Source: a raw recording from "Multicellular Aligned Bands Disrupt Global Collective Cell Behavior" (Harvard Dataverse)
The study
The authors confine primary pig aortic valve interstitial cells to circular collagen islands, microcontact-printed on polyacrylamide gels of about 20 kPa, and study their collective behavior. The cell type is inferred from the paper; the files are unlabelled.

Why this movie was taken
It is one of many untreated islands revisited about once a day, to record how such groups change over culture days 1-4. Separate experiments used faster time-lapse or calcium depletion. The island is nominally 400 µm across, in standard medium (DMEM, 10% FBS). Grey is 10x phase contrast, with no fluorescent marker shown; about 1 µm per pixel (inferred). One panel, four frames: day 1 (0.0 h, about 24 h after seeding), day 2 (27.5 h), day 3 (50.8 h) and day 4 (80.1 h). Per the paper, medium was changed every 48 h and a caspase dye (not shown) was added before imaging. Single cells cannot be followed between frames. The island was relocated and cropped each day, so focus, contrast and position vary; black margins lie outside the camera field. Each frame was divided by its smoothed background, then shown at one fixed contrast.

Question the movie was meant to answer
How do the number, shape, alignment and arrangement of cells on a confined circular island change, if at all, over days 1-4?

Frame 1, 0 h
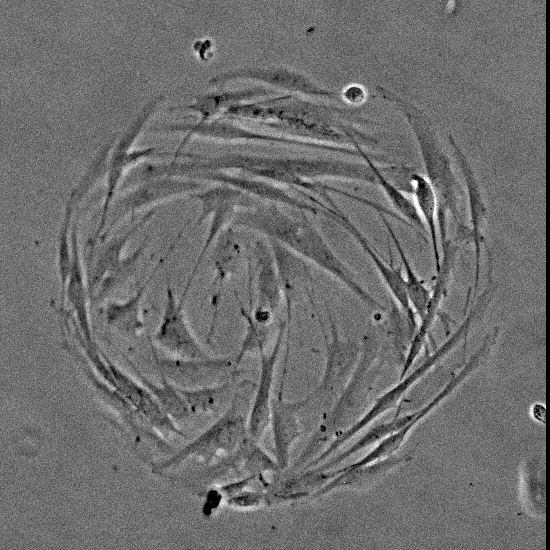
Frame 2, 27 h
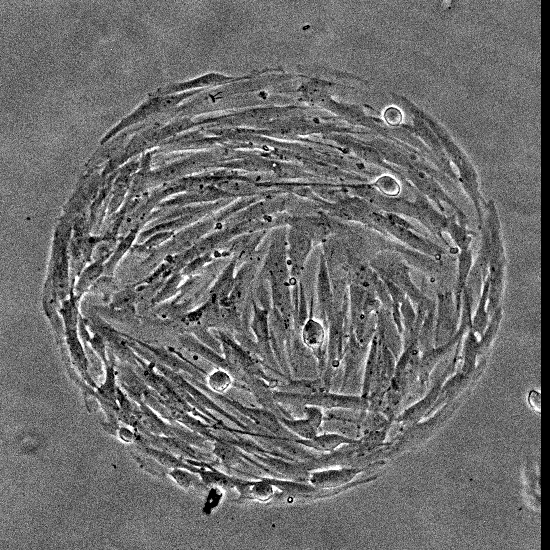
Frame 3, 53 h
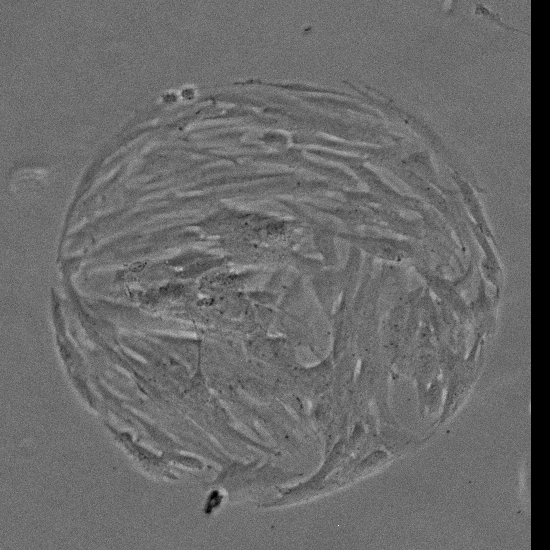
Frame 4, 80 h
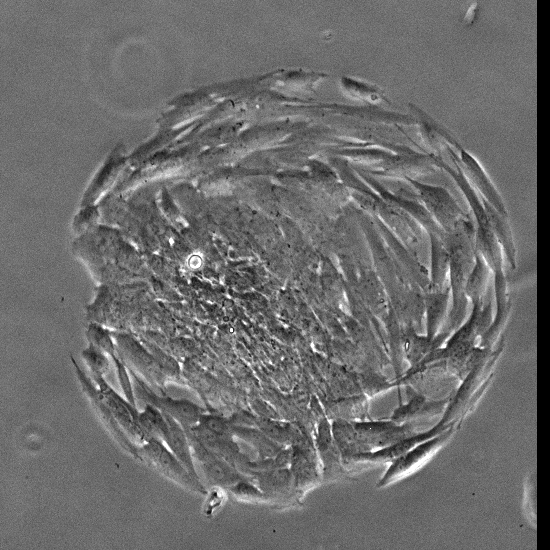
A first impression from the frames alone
The central cell axis may turn in the same sense at both later visits, while its rim pole creeps in step. Seen: inward of the left-rim convergence, cells slant up to the right at 27 h, lie left to right on day 3, and slant down to the right on day 4. Both steps are clockwise in this view. The meeting point of arc and centre also moves clockwise, from the left rim toward the upper left. Off-island debris suggests the last view is rotated by only a few degrees, too little to explain this. Inference: the pattern may turn as a two-pole structure whose end slides along the boundary, rather than being rebuilt at random each day. A consistent sense would suggest chiral cell motion. Takeover of the centre by the lower-left band would look similar, and orientation repeats every 180 degrees, so two daily steps cannot prove the path.

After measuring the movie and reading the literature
One cell patch realigns; no whole-island turning shown
On 1 of 4 round islands of heart-valve cells, a patch left of centre points about 35 degrees further clockwise at each of two daily visits, but only 6 of 29 measured patches on that island do this both times, so it looks more like a poorly ordered pattern rearranging than a whole structure turning.

Elongated valve cells on a round island line up with the rim, and on the other three islands opened they form a central band between two poles. The first reader proposed that in island 9-2 the central axis turned clockwise twice while its left pole crept along the rim, perhaps through chiral motion.

What cannot be tested comes first. Cells cannot be followed between daily stills, and orientation repeats every 180 degrees, so neither path nor cause is known. The source paper could not be opened.

The last visit is rotated by only 2.3 degrees, so cropping and remounting did not produce the steps. Smoothing could blend two directions into a false intermediate one, but at fine scale the day-3 left patch still has a single peak.

Left of centre, cells pointed at about 42, 3 and -33 degrees on days 2, 3 and 4, clockwise at both steps in every filter setting. Yet only 6 of 29 coherent patches turned clockwise twice and 6 turned in opposite senses. Right of centre the last step was 37 degrees anticlockwise. The lower-left band and top arc kept their angles, and the core had little shared direction on days 2 and 3. There was no single axis to turn.

Some measurements favour the reader. Clockwise patches outnumber anticlockwise ones, 13 to 4 and 15 to 6 of 29. The left rim zone's centroid does move clockwise, by about 7 then 15 degrees, but by widening toward the upper left, and by less than half of the local turns.

None of three other islands repeats it. Their axes moved by 10 degrees or less per day after day 2, one of them anticlockwise. Island 9-2 is the poorly ordered one.

I favour late rearrangement of a multi-domain island. Area connected to the lower-left band was 19%, 18% and 44% of the disc on days 2, 3 and 4. Spread of that band can therefore explain the last step on the left, but not the first. The first step passes through an intermediate angle and may be real local reorientation or spreading of the upper arc. The right side did not join the band by day 4 (27 degrees off). A change in the visible layer on day 4 is possible, since fine ridges appear in 4 of 4 islands.

Two-pole order in discs is known for spindle cells, and ordering by defect loss for myoblasts. What is left is one island's slow rearrangement. Imaging poorly ordered islands every 10-20 minutes on days 1-4 would separate rotation from replacement.

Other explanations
1. Real clockwise reorientation within the left domain, not the island (about 25%). For: even steps of about -45, -37, -35; single day-3 peak; 13 v 4 and 15 v 6 patches clockwise. Against: 6 of 29 patches do it twice, right side opposes at the last step, end angle equals a band already present; daily sampling, 180-deg ambiguity.
2. Whole two-pole structure turning with a sliding pole, chiral (about 7%). For: rim-zone centroid moves clockwise at both steps (7, 15 deg). Against: no single axis on days 2-3; lower-left band and top arc fixed; right side opposite; rim zone widens and lags; 0 of 3 islands repeat, and 5-1 drifts the other way.
3. A different layer in view on day 4 (about 8%): fine ridges cover the centre in 4 of 4 islands. In the other 3, the axis there stays within about 10 deg of day 3, which argues against but does not exclude it.
4. Remounting or display: excluded for the size of the steps (2.3 deg).

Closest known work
Nearest opened: PMC8767198, which reviews Duclos et al.: spindle cells in a disc align with the rim, with two +1/2 defects at an energy-minimising radius. Same: rim-aligned two-pole state. Differs: theory and steady positions; no day-by-day rearrangement of valve cells. Left as new: one island's slow rearrangement. PMC10019763 (opened, passages): unconfined C2C12 sheets, no new defects after confluence, defect annihilation, layering at stationary +1/2 defects. Differs: boundary-free, crisscross layers. PMC8478414 (opened, passages): REF fibroblasts on circles, radial alignment at the edge; not two poles. PMC10942803 (opened, passages): C2C12 tilt bias over many rings; a handedness, but not a turning axis. PMC5789434 (opened, passages): passive nematic model where a defect assembly can rotate globally in certain geometries; no cells. PMC10334361: could not be opened.

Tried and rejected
Remount rotation (2.3 deg). Single core axis as a measure: order too low on days 2-3. Takeover by the lower-left band at both steps: rejected for day 2-3, 19% then 18%; an earlier day-3 test failed on its seed pixel and was redone. Pure two-angle mixture on day 3. My earlier statements that both flanks converge on the band and that the pole does not move were too strong and are dropped. Exact defect positions vary with smoothing. Chirality: 4 islands cannot test a population bias.

